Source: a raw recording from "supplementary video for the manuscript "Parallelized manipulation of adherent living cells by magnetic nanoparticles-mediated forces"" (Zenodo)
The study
The authors load cells with magnetic nanoparticles by endocytosis, plate them on PDMS-coated arrays of 100 µm permalloy pillars, and magnetise the pillars with external magnets. Field gradients of 1,000-10,000 T/m arise within tens of µm of two opposite pillar edges. Several cell types were filmed.

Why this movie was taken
It is an author-selected example with rat PC12 cells, differentiated for 5 days with NGF, on poly-D-lysine-coated PDMS. Grey is transmitted light; red is rhodamine on the iron-oxide nanoparticles (brightness uncalibrated). The black block at the bottom is the upper part of a pillar; its top edge is a magnetic pole, with the 100 mT field along the image's vertical axis. The field is on throughout, at 37 °C. There are 130 frames, 5 min apart, 0 h to 10 h 45 min of a 24 h experiment; about 0.53 µm per pixel (inferred). The whole view, pillar included, drifts about 22 µm right and slightly up over the first 11 frames. Red fringes on the pillar may not be cell signal. The source is a compressed colour overlay with labels covered. There is no nanoparticle-free control movie.

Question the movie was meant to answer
Do the position and shape of nanoparticle-loaded PC12 cells, and the distribution of their red signal, change relative to the pillar's pole over time, and if so how?

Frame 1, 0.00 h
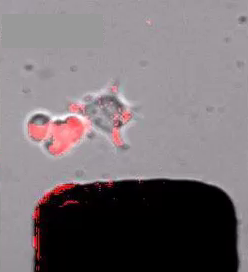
These are rat PC12 cells, a chromaffin-derived line in which NGF drives a neuron-like programme: actin-rich tips advance, microtubules extend behind them, and neurites grow. Before plating, they endocytosed rhodamine-tagged iron-oxide particles, which probably sit in endosomes and lysosomes that motors normally carry along microtubules. Near the magnetised pole, each loaded vesicle should also be pulled up the field gradient. The pull could move vesicles within the cytoplasm, or pass through cytoskeleton and membrane to the whole cell, opposed by motors, cortical tension and adhesion to poly-D-lysine. The experiment asks which of these yields.

At the start, a small cluster lies roughly 15-25 µm from the pole edge, judged against the 100 µm pillar, so within reach of steep gradients. One cell is spread and angular, with several short processes pointing in different directions. Its particle signal is concentrated in these processes, including one directed at the pole whose tip is unlabelled. Beside it, a round cell and a lobed one, possibly two cells, are compact, probably weakly adherent, and heavily loaded. The round cell's signal fills its pole-facing part and leaves the far cap clear, which suggests particles already pulled poleward, though one frame cannot exclude chance asymmetry.

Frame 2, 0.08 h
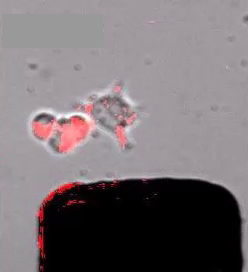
Over these five minutes the cells hold their ground: the cluster, neighbouring debris and pillar all shift together by about 2.5 µm, so this is stage drift and the magnetic pull has not visibly displaced any cell toward the pole. Adhesion and cortical tension seem sufficient for now.

Inside the cells, particle-bearing compartments probably rearrange. In the spread cell, signal in the process beside the compact neighbours thins at its outer end and concentrates near the soma, roughly 3 µm beyond drift. That direction is mainly sideways to the gradient, so microtubule transport or process retraction is likelier than magnetic pull. The pole-directed process keeps its loaded shaft and unlabelled tip.

The round cell's asymmetry persists. However, the lobed group now shows a larger unlabelled lobe on its lower, pole-facing side, through cell turning or vesicle redistribution, which argues against simple poleward packing everywhere. Its outline is unchanged and its labelled area shrinks by about 13%, with the dimmest signal lost first, so part of this clearing may simply be label falling below the visible limit.

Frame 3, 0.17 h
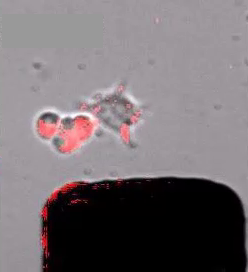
The cells still hold their positions against the magnetic pull: after allowing for about 2 µm of shared drift, neither the compact cells nor the spread cell has moved toward the pole.

In the lobed group, a rounded lobe on the side away from the pole loses its particle signal and so stands out, while the clear lobe nearer the pole does not grow further. The outline of the group stays the same, so this is a change in where label is visible rather than a new bleb. A nucleus displacing vesicles could keep that lobe clear. Fading is the other candidate, because the signal on the pillar's edge, which is not in any cell, weakens by about 17% in the same interval. The round cell keeps its clear far cap.

In the spread cell's pole-directed process, the particle signal ends about 1 µm further from the unlabelled tip, so vesicles are not visibly accumulating there. The process beside the compact cells loses most of its remaining signal, at the soma end as well as the outer end. The inward shift seen five minutes earlier is therefore not followed by accumulation near the soma; its cargo has dispersed, left focus or dimmed.

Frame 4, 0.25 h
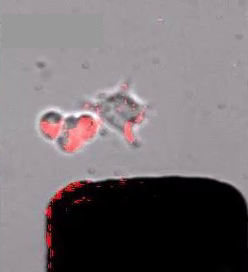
The cluster still resists the magnetic pull. Once about 2 µm of shared drift is removed, neither the compact cells nor the spread cell has moved closer to the pole, so any vesicle-borne force remains below what adhesion and cortex can hold.

The lobed group keeps its particle-free lobe on the side away from the pole, in the same place as five minutes ago. In other cells blebs expand within about 30 seconds and retract within a minute or two [PMC4632591], so a nucleus or another stable region that excludes vesicles is a better explanation than a bleb. Particle signal keeps thinning along the group's edges, about 10% of its labelled area in five minutes. The round cell's labelled area hardly changes. Loss at the dimmer margins without a matching gain elsewhere fits fading or vesicles leaving focus better than directed transport.

In the spread cell's pole-directed process, the loaded, slightly curved shaft and unlabelled tip persist. The gap between signal and tip has not widened further, so vesicles show no sustained retreat or poleward advance.

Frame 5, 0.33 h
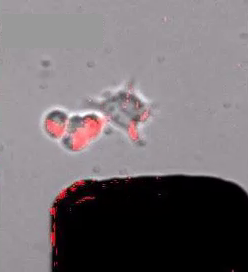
The cells still keep their distance from the pole: after removing about 2.5 µm of shared drift, neither the compact bodies nor the tip of the pole-directed process has advanced, so adhesion and cortex continue to hold.

In the lobed group, the particle-free region away from the pole now extends down the side facing the round cell, and a thin clear cap tops the neighbouring lobe. Poleward displacement of vesicles could contribute, but the group's labelled area falls by about 14% with no gain at the pole-facing margin, and the round cell also loses some signal, including along its lower margin. The signal on the pillar edge drops by a similar 15%, so fading of the label probably explains much of this clearing.

The spread cell's process behind the compact bodies has lost almost all its signal, with only scattered spots left there and between the opposite upper process and the soma. Transport toward the soma could empty it, but the missing signal does not reappear elsewhere. The pole-directed shaft remains loaded, without visible accumulation at its tip.

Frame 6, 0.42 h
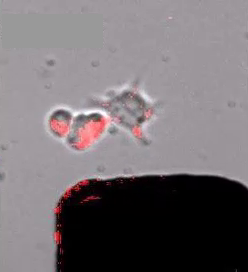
The particle-bearing compartments show no net gain toward the pole, although the clear cap on the lobe nearer the spread cell deepens by about 2 µm. That cap shifts the average position of the group's signal slightly poleward, but the labelled area shrinks by about 8% and the pole-facing lobe gains only a few specks. The group's outline does not change. Magnetic pull on vesicles could deepen a far-side cap, but so could fading of its dimmer signal, and the pillar-edge signal weakens by about 16% at the same time. The round cell's cap hardly changes.

The cells themselves remain anchored: after about 2.5 µm of shared drift is removed, none approaches the pole.

In the spread cell's pole-directed process, the signal shortens from about 10 to 6 µm, mostly by losing its soma-side end. Its total brightness falls by about 40% without the rest of the shaft becoming brighter, so vesicles have not been compacted toward the tip. They have left focus, moved back into the soma or dimmed. The process behind the compact cells shows at most a few faint spots.

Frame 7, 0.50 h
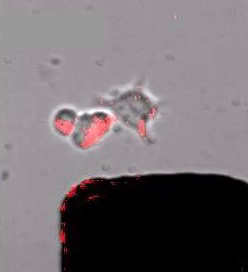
The particle-bearing compartments show no sustained movement toward the pole. In the lobed group, signal regains about half a micrometre of the clear cap beside the spread cell and shrinks along the left margin of the pole-facing lobe. These are small changes in opposite directions, so vesicle shuffling and the continuing slow loss of signal fit better than steady magnetic pull. The round cell keeps its clear far cap and a fully loaded pole-facing part, making it the only stable asymmetry consistent with pull.

In the spread cell's pole-directed process, the loaded stretch lengthens again to roughly 8 µm, mainly by regaining its soma-side end. Its front has not advanced toward the unlabelled tip. Because the pillar-edge signal still falls, this recovery is not a general brightening; two-way microtubule transport or a change of focus could explain it.

All the cells stay anchored, sharing the roughly 2.5 µm drift of pillar and debris.

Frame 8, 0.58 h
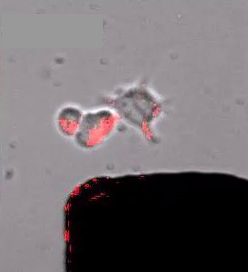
The loaded process is the main site of change: its particle-bearing compartments now lie nearer its tip. After about 2.5 µm of shared drift is removed, the front of the signal has advanced about 1.5 µm toward the unlabelled tip and its soma-side end has shifted slightly the same way, while the tip itself has not moved. Magnetic pull along the shaft could do this, but so could plus-end-directed transport, if microtubules here mostly point their plus ends outward, as they do in axons; both would push vesicles the same way. The advance is about the size of the retreat noted at 0.17 h, so it needs to persist before it means anything.

In the lobed group, the clear cap beside the spread cell stays where it was, changing by about half a micrometre on one side only. The labelled area keeps shrinking, by about 8%, in step with the weakening signal on the pillar edge, so slow fading remains a simpler reading than poleward packing. The round cell's clear far cap is unchanged, and every cell remains anchored.

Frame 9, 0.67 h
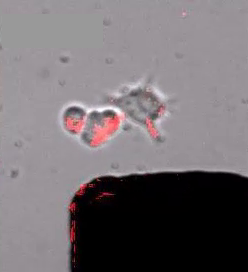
The cells are still holding against the magnetic pull. Compact bodies, spread cell and process tip all share the drift of pillar and debris, so adhesion and cortex show no sign of yielding.

In the pole-directed process, the particle signal keeps the forward position it reached at 0.58 h, and fills the shaft more evenly. Part of this filling may be a small general brightening, because the pillar-edge signal also recovers slightly. The signal neither advances further nor builds up against the unlabelled tip. Vesicles therefore probably moved out and then stalled, perhaps because motors, cytoskeletal crowding or the narrow tip oppose further entry. Two matching frames are still too few to credit the magnet over plus-end transport.

The lobed group keeps its outline and its labelled area, so neither shape nor cargo shifts measurably toward or away from the pole. The round cell keeps its clear far cap, though its pole-facing rim is thinly clear, so its particles are not packed tightly against the nearest membrane.

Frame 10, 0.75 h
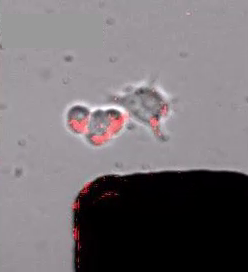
In the lobed group, particle-bearing compartments rearrange around a rounded, nearly particle-free centre. The signal, which formed a broad diagonal band, is now a crescent along the pole-facing margin and the side nearest the spread cell. Signal on the left side of the pole-facing lobe doubles, although the label as a whole weakens in cells and on the pillar edge, so fading can clear the centre but cannot produce this gain. It probably reflects vesicles crowded around a nucleus or similar body, with some poleward pull possible, if it persists.

The round cell's clear cap deepens by roughly 1 µm, and its signal reaches about 1 µm nearer the pole-facing rim. Poleward packing in both compact cells fits magnetic pull, though slight cell turning could do the same.

The spread cell behaves differently: signal in its pole-directed process thins toward the tip, its front falling back by about 1.7 µm, and concentrates at the soma-side base. The advance I noted at 0.58-0.67 h therefore did not last; two-way microtubule transport or focus change explains it better than steady pull. Tip and cell bodies remain anchored, moving only with the shared drift.

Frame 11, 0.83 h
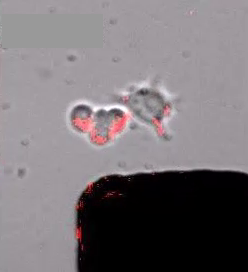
The lobed group is pulling apart into two lobes, probably two cells. A notch opens on its pole-facing side, and the continuous particle-bearing crescent splits into a cup filling the pole-facing tip of the central lobe and a band along the outer side of the lobe beside the spread cell. Rising cortical tension or loosening cell-cell contact could do this, and the clear area between them now reaches almost to that tip, so it was not simply the rounded nucleus-like centre I proposed at 0.75 h.

The pole-facing gain has persisted: vesicles now also occupy the tip's previously clear left side, while the far end stays clear, matching the round cell. This is better evidence for poleward packing, though turning remains possible. The tip itself has not advanced beyond the shared drift.

In the spread cell's pole-directed process, signal evens out along the shaft again, reversing its concentration at the base and fitting two-way transport or focus change. Its unlabelled tip stays anchored.

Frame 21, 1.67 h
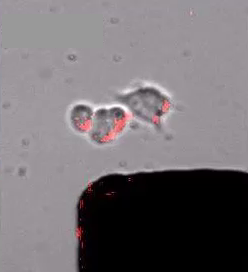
The spread cell is withdrawing its processes, including the one directed at the pole, so its cytoskeleton is pulling against any magnetic tug. Its upper spikes shrink within about half an hour and its outline smooths. The pole-directed shaft persists through 1.50 h, then by 1.67 h thins and shortens to a stub with signal only at its base. Weakened adhesion or actomyosin contraction could do this. A dark body stays where the process ended, so the unlabelled "tip" I treated as an anchor may have been debris or a remnant left behind.

The lobed group did not keep separating: the pole-facing notch I read at 0.83 h closes by about 1.08 h. Its poleward gain is also partly lost, as signal leaves the tip's left side but stays along the flank nearest the spread cell. The round cell's signal shrinks by about half and ends concentrated toward its neighbour, with the far cap still clear. Turning or vesicle transport could explain this shared sideways bias. The overall loss of label, which the pillar edge shares, could also leave only the most densely loaded flank visible. Neither compact body has moved closer to the pole.

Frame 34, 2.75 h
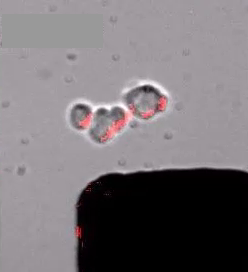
The spread cell draws in the last of its processes and is rounding up, so actomyosin tension probably now outweighs its adhesion to poly-D-lysine. The pole-directed stub is absorbed first, by about 2.17 h, and the pointed end above the compact cells is pulled in last, by 2.75 h, leaving only a shoulder on that side. The pole-facing margin retreats roughly 5-7 µm from where the stub ended, opposite to the magnetic pull. The dark body stays put, supporting debris or a left-behind remnant rather than a living tip.

As the stub disappears, its particle-bearing compartments spread along the pole-facing cortex toward the compact cells, while a second patch stays on the opposite flank. The cell's far side remains clear, as in its neighbours. Magnetic pull could hold vesicles there, but they also started there, at the stub's base.

The lobed group's signal narrows into a diagonal band, and the round cell's stays beside its neighbour. I called this bias sideways, but near the pillar's rounded corner it may partly follow the gradient. Fading of weaker signal may contribute to the narrowing. Neither compact body advances.

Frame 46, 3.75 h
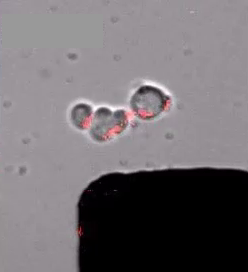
The former spread cell is still rounding up: the shoulder facing the compact cells is drawn in mostly by about 3.25 h, then the cell stays nearly spherical. Continued cortical contraction with weakening adhesion would explain this. Its particle-bearing compartments on that flank and along the base merge into one crescent at the pole-facing cortex, which then persists, while the opposite patch stays in a small bulge. Magnetic pull could help hold the crescent, but the bulge patch shows that not all cargo is drawn there, and cortical contraction could also gather vesicles.

As the cell withdraws, a labelled patch remains in the narrow gap beside the lobed group. It probably marks a membrane bridge or an edge of either cell, or material left behind.

The lobed group's band thins and breaks intermittently but stays on its pole-facing side, and the round cell keeps its clear far cap. No cell body moves closer to the pole.

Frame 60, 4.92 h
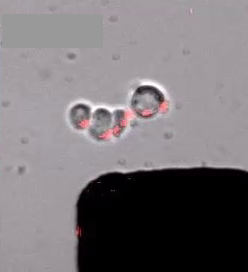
The lobed group is dividing into two bodies again, more convincingly than at 0.83 h. Between about 4.75 and 4.92 h the cleft extends from the side away from the pole through to a notch in the pole-facing margin, leaving an oval body and a slender one beside it. Rising cortical tension in two touching cells could do this, but the earlier notch closed, so this one must persist. The particle band stays on the pole-facing side and breaks into patches around the new boundary.

In the round cell, signal disappears from the upper part of the flank beside the neighbour, mostly by 4.33 h and with little change after. The upper edge of the labelled patch recedes about 2 µm toward the pole, but its lower edge advances only about half a micrometre and its area shrinks by roughly a quarter. Poleward gathering is possible, yet vesicles leaving focus or dimming would look much the same, and slight cell turning could also do it.

The former spread cell rounds further. Its crescent contracts by about 4.17 h to a patch at the pole-facing base, while the opposite patch persists at or just outside the smoother outline, perhaps in a small protrusion or remnant. No cell body approaches the pole.

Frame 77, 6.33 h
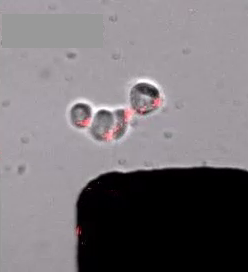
The lobed group puts out a short, thin, unlabelled process toward the pole, the first new extension on that side. A dark nub appears at the slender body's pole-facing tail by about 5.1-5.4 h and lengthens to roughly 4 µm between 5.6 and 6.0 h. It then thins to a barely visible line by 6.33 h. It could be an actin-driven filopodium or a membrane tether; no particles enter it, and cargo in the slender body itself is sparse beside it.

The former spread cell keeps contracting and shifts about 1-2 µm away from the pole, so its cortex and remaining attachments still outweigh the magnetic pull. Its labelled patch on the side away from the neighbours moves inward by roughly 4 µm, mostly after 5.67 h, and ends inside the outline, so it was probably a small protrusion being reabsorbed. The patch at the pole-facing base first spreads along the cortex, then thins to scattered spots, so steady pull is not packing cargo there. The labelled patch beside the lobed group stays put, and could be a tether.

The lobed group again fails to divide: its pole-facing notch smooths over by about 5.67 h, although the inner boundary remains, fitting two cells pressed together. The round cell's cargo stays low with a clear far cap. No cell body approaches the pole.

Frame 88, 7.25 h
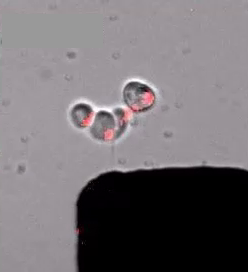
The thin, unlabelled process from the lobed group lengthens toward the pole. The short stub of about 6 h survives as a barely visible line, is traceable well into the gap by 6.75-6.92 h, and darkens at 7.17-7.25 h to span roughly 10-12 µm. It does not visibly reach the pillar. It springs from where the slender body's tail meets the oval body, so either cell may own it. An actin-driven filopodium, early neurite or membrane tether drawn out by magnetic force would all fit. Particles gathered in a compact patch near its base make pull plausible, but none enter it.

Elsewhere, cargo does not simply follow the pole. The round cell's particles spread about 1.5 µm back up the flank beside its neighbour, so the low position they held at 4.33-6.33 h was not stable. The slender body loses signal from its lower part.

The former spread cell shifts about 3 µm, mostly sideways toward its neighbours, mainly by 6.92 h. Contraction through its remaining contacts, possibly the labelled bridge, would explain this better than the magnet. Its flank cargo moves with it, then broadens inward and brightens by 7.25 h, which general fading cannot produce.

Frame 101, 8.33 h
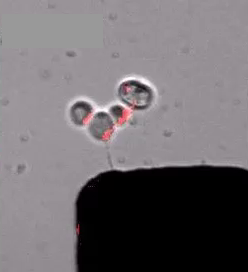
The thin process persists and now visibly reaches the pillar edge, from about 7.83 h, so it is a real structure. As the slender body's tail draws up, the process is left rooted at the oval body's base. Its pole end stays put while its base shifts sideways about 3-4 µm with the body, tilting the strand by 8.00 h. It is therefore probably anchored at the pillar, as a retraction fibre, adherent filopodium or membrane tether. Dark beads appear along it at 7.75-8.00 h and its pole-side segment darkens by 8.17 h, so material may be moving outward, but no particle signal enters it. Loaded vesicles are not pulling from within at detectable levels.

The lobed group separates again. A pole-facing notch opens by 7.83 h and holds as the slender body becomes compact and rounded, consistent with cortical contraction in two touching cells. Cargo concentrates on each body's pole-facing flank, and the slender body's labelled area roughly doubles, so its vesicles have gathered or come into focus.

In the former spread cell, cargo moves the other way, crossing to the side away from the pole mainly between 7.58 and 7.83 h, then dimming. Rolling of this loosely attached cell or vesicle transport could explain it; direct magnetic pull would not. No body advances poleward.

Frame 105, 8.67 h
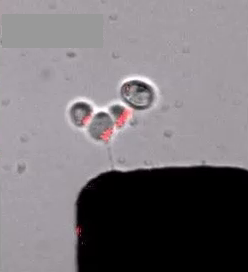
The former spread cell seems to loosen its labelled connection to the slender body. Signal still reaches into its pole-facing base at 8.42 h, is gone by 8.50 h and does not return, while the slender body keeps its cargo at the shared boundary. The former spread cell also becomes a smoother oval and sits perhaps 1 µm farther from its neighbours. A retracting bridge under cortical tension would explain this, and the two cells still touch, so they have not clearly separated. Its remaining patch on the side away from the pole keeps fading in place, more likely through vesicles dispersing or leaving focus than through poleward transport.

The oval and slender bodies stay separated by their notch, each with cargo on its pole-facing flank, and the round cell changes little. The strand stays straight, anchored and free of detectable particles, without visibly shortening. It therefore shows no sign of hauling the oval body in, and no body advances toward the pole.

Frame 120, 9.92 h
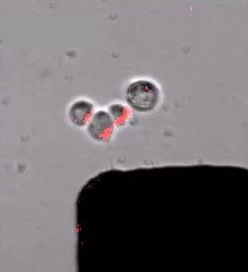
The oval body keeps its strand to the pillar, but the strand grows fainter. Its contrast falls to roughly half to two-thirds of its 8.00-8.67 h level from about 9.2 h, and at 9.92 h only parts are obvious in a single frame, although the line can still be followed between the same two ends over neighbouring frames. Thinning or a change of focus would explain this; no particle signal enters it as it fades. The body neither recoils from the pole nor advances, so there is no sign of a released load.

The former spread cell rounds from an oval to nearly spherical, mostly by 9.33 h, and shifts roughly 2 µm sideways away from the slender body, consistent with cortical contraction and a loosened contact. Its old patch disappears. A small labelled spot appears by 9.50-9.92 h beside a dark inclusion, still on the side away from the pole. The inclusion itself shifts within the cell, so rolling or vesicle transport fits better than magnetic pull.

The other three cells keep their biased cargo with only small fluctuations, and none moves poleward.

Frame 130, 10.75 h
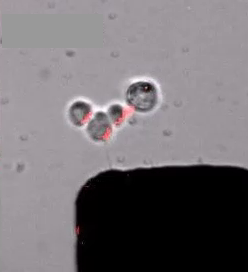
The oval body still holds its strand to the pillar at the end. The strand flickers in visibility: its pole-side part is clearest from 10.17 h, and a faint line spans much of the gap by 10.50-10.75 h along the same path. Changing focus or tension explains this better than loss and rapid regrowth. The strand carries no detectable particles, and no cell is hauled poleward.

The slender body's cargo now stretches about 1-2 µm toward the former spread cell. This extension is present by 10.08 h, fluctuates, and touches that cell's pole-facing base at 10.75 h. A remaining membrane bridge could persist there, so the loosening I described at 8.67 h may have been incomplete. Movement sideways and away from the pole argues for vesicle transport or cell deformation over magnetic pull.

The former spread cell's spot only flickers. The other cells retain biased cargo, but without a no-particle or field-off control, the magnet's contribution remains unproven.

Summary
NGF-treated PC12 cells oppose poly-D-lysine adhesion with actomyosin tension, while their particles probably sit in vesicles moved by microtubule motors. Magnetic pull can add to these forces. Over the first 0.83 h the cells shared the pillar's drift, vesicles in the pole-directed process shifted both ways by 1-2 µm, and the labelled area of the cells halved while the non-cell signal on the pillar fell even more. The spread cell then withdrew: its process was a stub by 1.67 h and gone by about 2.17 h, and the cell was nearly spherical by 3.75 h. Contraction outweighing adhesion explains this best. Its pole-facing cargo crescent later dispersed, and cargo appeared on the far side from about 7.8 h. The lobed group repeatedly notched and smoothed, then separated from about 7.83 h into two bodies, probably two cells. An unlabelled process budded from the slender body's tail at about 5.1-5.4 h, crossed the gap, reached the pillar by 7.83 h, and stayed rooted at the oval body's base, faint, to the end. Particle signal in the three compact bodies shrank to narrow bands biased towards the pole and sideways, but no body advanced.

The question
Partly. Positions are the clearest: after drift, the lobed group stays about 15 µm and the round cell about 25 µm from the pole, while the spread cell's pole-facing margin retreats (0.83, 6.33 and 10.75 h). Shape changes strongly, but as rounding and separation; only the strand extends poleward. Signal distribution is harder to read. Large labelled areas at 0 h become small pole-facing and sideways bands by 6.33 h, but the dimmest signal goes first, the pillar fringes fade with it, and both other PC12 fields also fade, so bleaching or display probably explains much of the shrinkage. The exceptions are gains against this trend: the pole-facing lobe at 0.75-0.83 h, and a brightening at 7.2-7.9 h that includes cargo moving away from the pole. The round cell was already biased at 0 h, and the former spread cell ends with a spot opposite the pole. Channel offset is unlikely, since labelled and dark inclusions coincide in the neighbouring field. Without no-particle or field-off controls, magnetic causation is unresolved.

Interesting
1. The spread cell lost all its processes despite five days of NGF. In another field of the same experiment, also field-on, several cells kept long neurites for six hours or more before some shortened, so field and particles together do not force rapid withdrawal. Phototoxicity, particle load, NGF loss or magnetic stress could each weaken adhesion. I am confident of the withdrawal, not its cause. Compare loaded and unloaded cells with field or light exposure removed, and test ROCK or myosin inhibition.

2. The strand to the pillar stayed straight and carried no detectable particles while its base shifted sideways. A similar strand joins a neighbouring cluster to its pillar late in the adjacent field. It may be a membrane tether, retraction fibre or adherent filopodium. I am confident it is real, but unsure of its owner, identity or load. Image membrane, actin and tubulin, then cut it with a laser and measure recoil.

3. Labelled material lay between the slender body and the former spread cell from about 3.75 h, with interruptions. It could be a bridge passing vesicles; tunnelling nanotubes are known in PC12 cells and can carry mitochondria [PMC4572865]. My confidence is low, since overlapping cell edges could mimic it. Use confocal membrane imaging and mix differently labelled cells to test for transfer.

